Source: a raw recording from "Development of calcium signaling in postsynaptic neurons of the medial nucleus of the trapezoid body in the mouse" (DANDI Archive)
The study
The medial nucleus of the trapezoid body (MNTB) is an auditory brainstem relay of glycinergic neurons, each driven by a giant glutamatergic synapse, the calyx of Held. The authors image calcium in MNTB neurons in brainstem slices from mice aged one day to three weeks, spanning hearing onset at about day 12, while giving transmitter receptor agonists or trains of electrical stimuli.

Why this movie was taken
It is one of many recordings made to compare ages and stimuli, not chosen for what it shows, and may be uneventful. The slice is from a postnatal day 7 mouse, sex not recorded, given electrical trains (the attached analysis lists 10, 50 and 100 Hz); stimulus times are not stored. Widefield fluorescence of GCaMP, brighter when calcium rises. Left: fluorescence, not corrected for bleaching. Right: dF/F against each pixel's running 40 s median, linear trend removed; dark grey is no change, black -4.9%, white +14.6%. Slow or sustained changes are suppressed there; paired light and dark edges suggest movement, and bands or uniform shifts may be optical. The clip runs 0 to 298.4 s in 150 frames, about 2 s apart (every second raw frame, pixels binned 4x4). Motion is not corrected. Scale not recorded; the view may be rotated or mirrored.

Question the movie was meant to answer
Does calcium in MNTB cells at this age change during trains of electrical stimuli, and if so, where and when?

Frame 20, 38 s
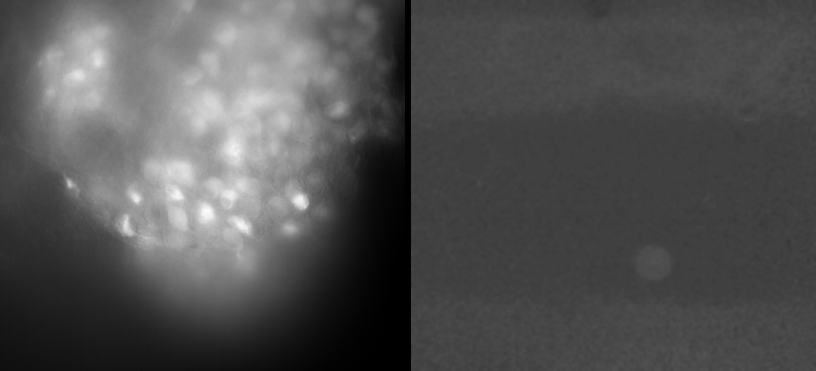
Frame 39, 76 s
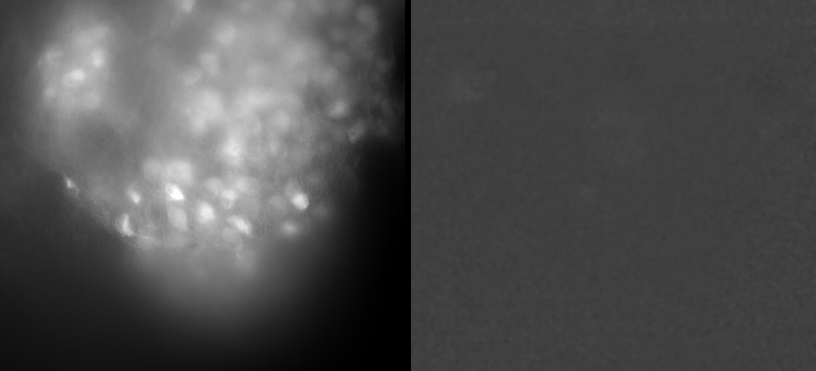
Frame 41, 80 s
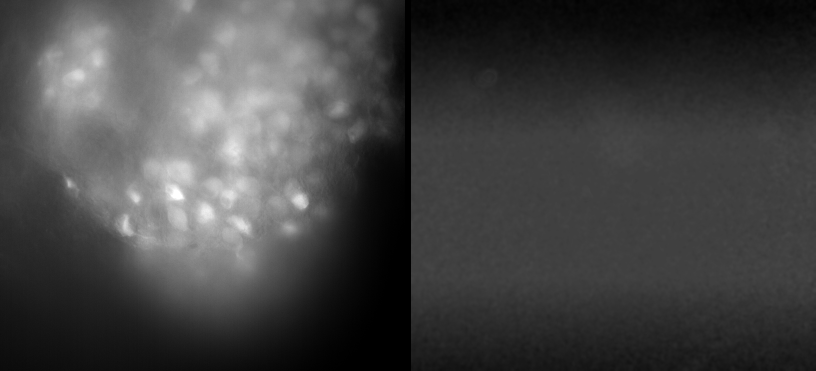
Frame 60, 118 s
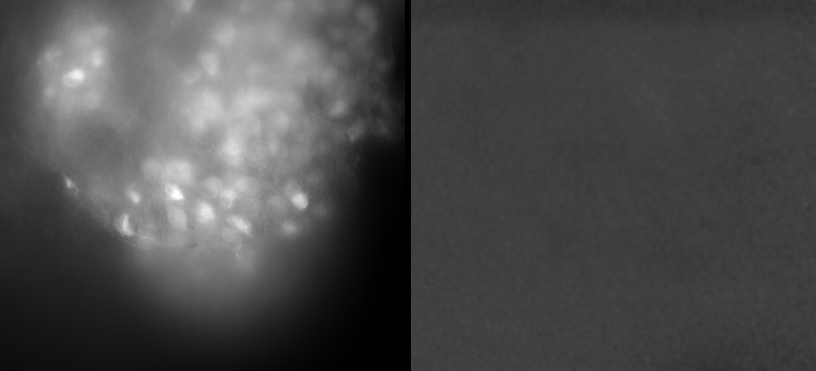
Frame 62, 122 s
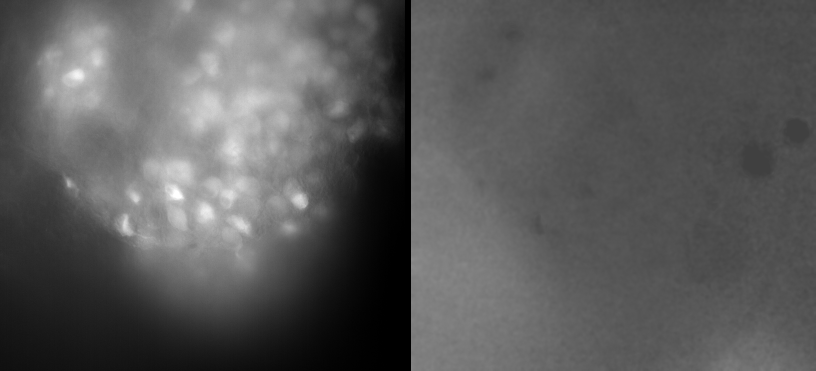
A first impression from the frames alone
Slow single-cell gains appear at the cell rim first and at the centre later. Seen: the smaller-cluster neuron is a faint outline at 80 s, a rim-bright disc at 84 s, a bright centre with a weaker surround at 92 s, and a small central spot at 102 s. The neuron facing that cluster is dark at 144 s, a ring with a darker centre at 160 s, and a filled disc at 170 s. The tip neuron is a dark ring at 42 to 50 s, then a small bright spot at 68 s. The body beyond the tip passes from ring to disc at 34 to 42 s. The notes treat these as slow gains but do not explain the shared outside-to-inside order. Established: GCaMP is usually kept out of the nucleus, and a filled nucleus often marks an unhealthy cell. Inference: the cytoplasm may gain signal first and the nucleus later, either because calcium reaches the nucleus late or because indicator enters it. Alternatives are swelling, which brightens a rim as the cell expands; defocus, especially for the body beyond the tip; and the running median, which fades whichever part rose first.

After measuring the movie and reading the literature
Rim-first calcium rings come from the baseline filter
Single brainstem neurons really do brighten slowly by about 5-9% in this slice, but wherever the centre could be timed (10 of 11 bodies) rim and centre brighten within about one second of each other, and the apparent outside-to-inside order is best explained by the running-median processing of the right-hand panel.

Limits first: the centre of the tip neuron is clipped by the display, so its order cannot be timed; lags under 2 s cannot be resolved; and the ring sequence was not replicated in another movie.

In this P7 slice a few MNTB neurons brighten one at a time, slowly. In the dF/F panel each named body passes from outline or ring to disc or spot, and the reader asked whether signal reaches the nucleus after the cytoplasm. The shapes are there in 4 of 4, and so are real raw gains of about 5-9%.

The order is not in the raw signal. Timed in concentric zones without the running baseline, the centre reaches half-rise within 1.1 s of the rim in 10 of 11 gaining bodies, less than one frame; none shows a centre lag of 2 s or more, and the exception is the clipped tip, which reads early. A 4 s delay placed in the centre was read as 2.9-5.1 s in the same 10. Fitting the centre as a delayed rim gives 0-1 s in the three unclipped named bodies, and a 4 s lag fits 25-64 times worse across the four. Against perfect synchrony, 8 of 11 lags are slightly positive (median 0.4 s) and one per-pixel map shows 1.5 s, one-sided. The gaining area does not expand in the three unclipped named bodies, and drift and sharpness are steady to 178 s.

The centred 40 s median can produce the rings. During a steady rise the median equals the current value, so a strongly rising centre reads zero, while a weaker rim, competing with bleaching and flicker, does not. Re-running the filter on the left panel recreates the right panel (slope 1.00, r 0.99), and giving each cell one shared time course recreates ring, disc and spot, explaining 98-99% of in-cell variance, though some frames match poorly (r down to -0.16 before the cluster cell's rise). Synthetic cells brightening in perfect synchrony gave ring then disc in 51 of 111 injections at 12% and 40 of 111 at 8%, against 0 of 111 with none. So the artefact is sufficient but not inevitable.

The source paper uses whole-cell averages and does not raise the question in the passages read. The nearest opened work finds no measurable nuclear delay (PMC1950097) or one of fractions of a second (PMC9795003). What causes the slow gains is untested; calcium-loaded surface neurons are one known possibility (PMC11232372, abstract only). The rim-to-centre claim should be dropped.

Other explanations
1. Nuclear calcium or indicator entry lagging cytoplasm by 2 s or more (about 2%). For: panel order; 8 of 11 lags slightly positive. Against: 0 of 11 bodies lag by 2 s or more; a 4 s lag fits 25-64 times worse. Untested: the clipped tip core; widefield blur, which mixes cytoplasm above and below the nucleus and dilutes a lag.
2. A real sub-2 s centre lag in addition to the artefact (not excluded; cannot be separated from blur and surround subtraction). It would not produce rings lasting 4-10 s.
3. Swelling (about 1%). For: tip area grows, confounded by clipping. Against: area steady or shrinking in the other 3 of 4.
4. Defocus or drift (about 1%). Against: drift under 1 px, sharpness flat to 178 s, cells change at different times.
5. Display clipping: accounts for the tip core only.
6. Noise: excluded for the gains (5-9%).

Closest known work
Nearest opened: PMC1950097 (opened), calcium crosses the nuclear envelope of hippocampal neurons with no measurable delay. Same question; differs in uncaging, dye and cell type. Agrees with the raw traces.
PMC9795003 (opened): nuclear calcium in cultured hippocampal neurons lags cytoplasm by fractions of a second (peak flux 0.6 vs 0.2 s); a real order, but far faster than 2 s sampling.
PMC13679670 (source, passages opened): whole-cell means only.
PMC11232372 (abstract opening only): GCaMP-filled neurons at the surface of traumatised neonatal slices; possible context for the slow gains.
Nothing is left as new biology. Two searches found no paper on median-filter rings, which is not evidence that none exists.

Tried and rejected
Display gamma 1.2 rejected (slope 0.83), 1/1.2 accepted (slope 1.00); zone timing repeated with the accepted one. Trailing median rejected (r about 0.63; centred 21 frames 0.92-0.93). Swelling, drift, focus and saturation tested. A looser injection criterion (rim brighter than core, which can also count a dark disc) gave 43 of 111 at 12%, 46 of 111 at 8% and 1 of 111 false positive. Could the clip's processing have produced the finding? Yes: the running median can produce the rings. Every-second-frame sampling, 4x4 binning and 8-bit display limit lag resolution and clip the tip. Not available: full 1 Hz raw frames, stimulus times, nuclear marker, optical sections.

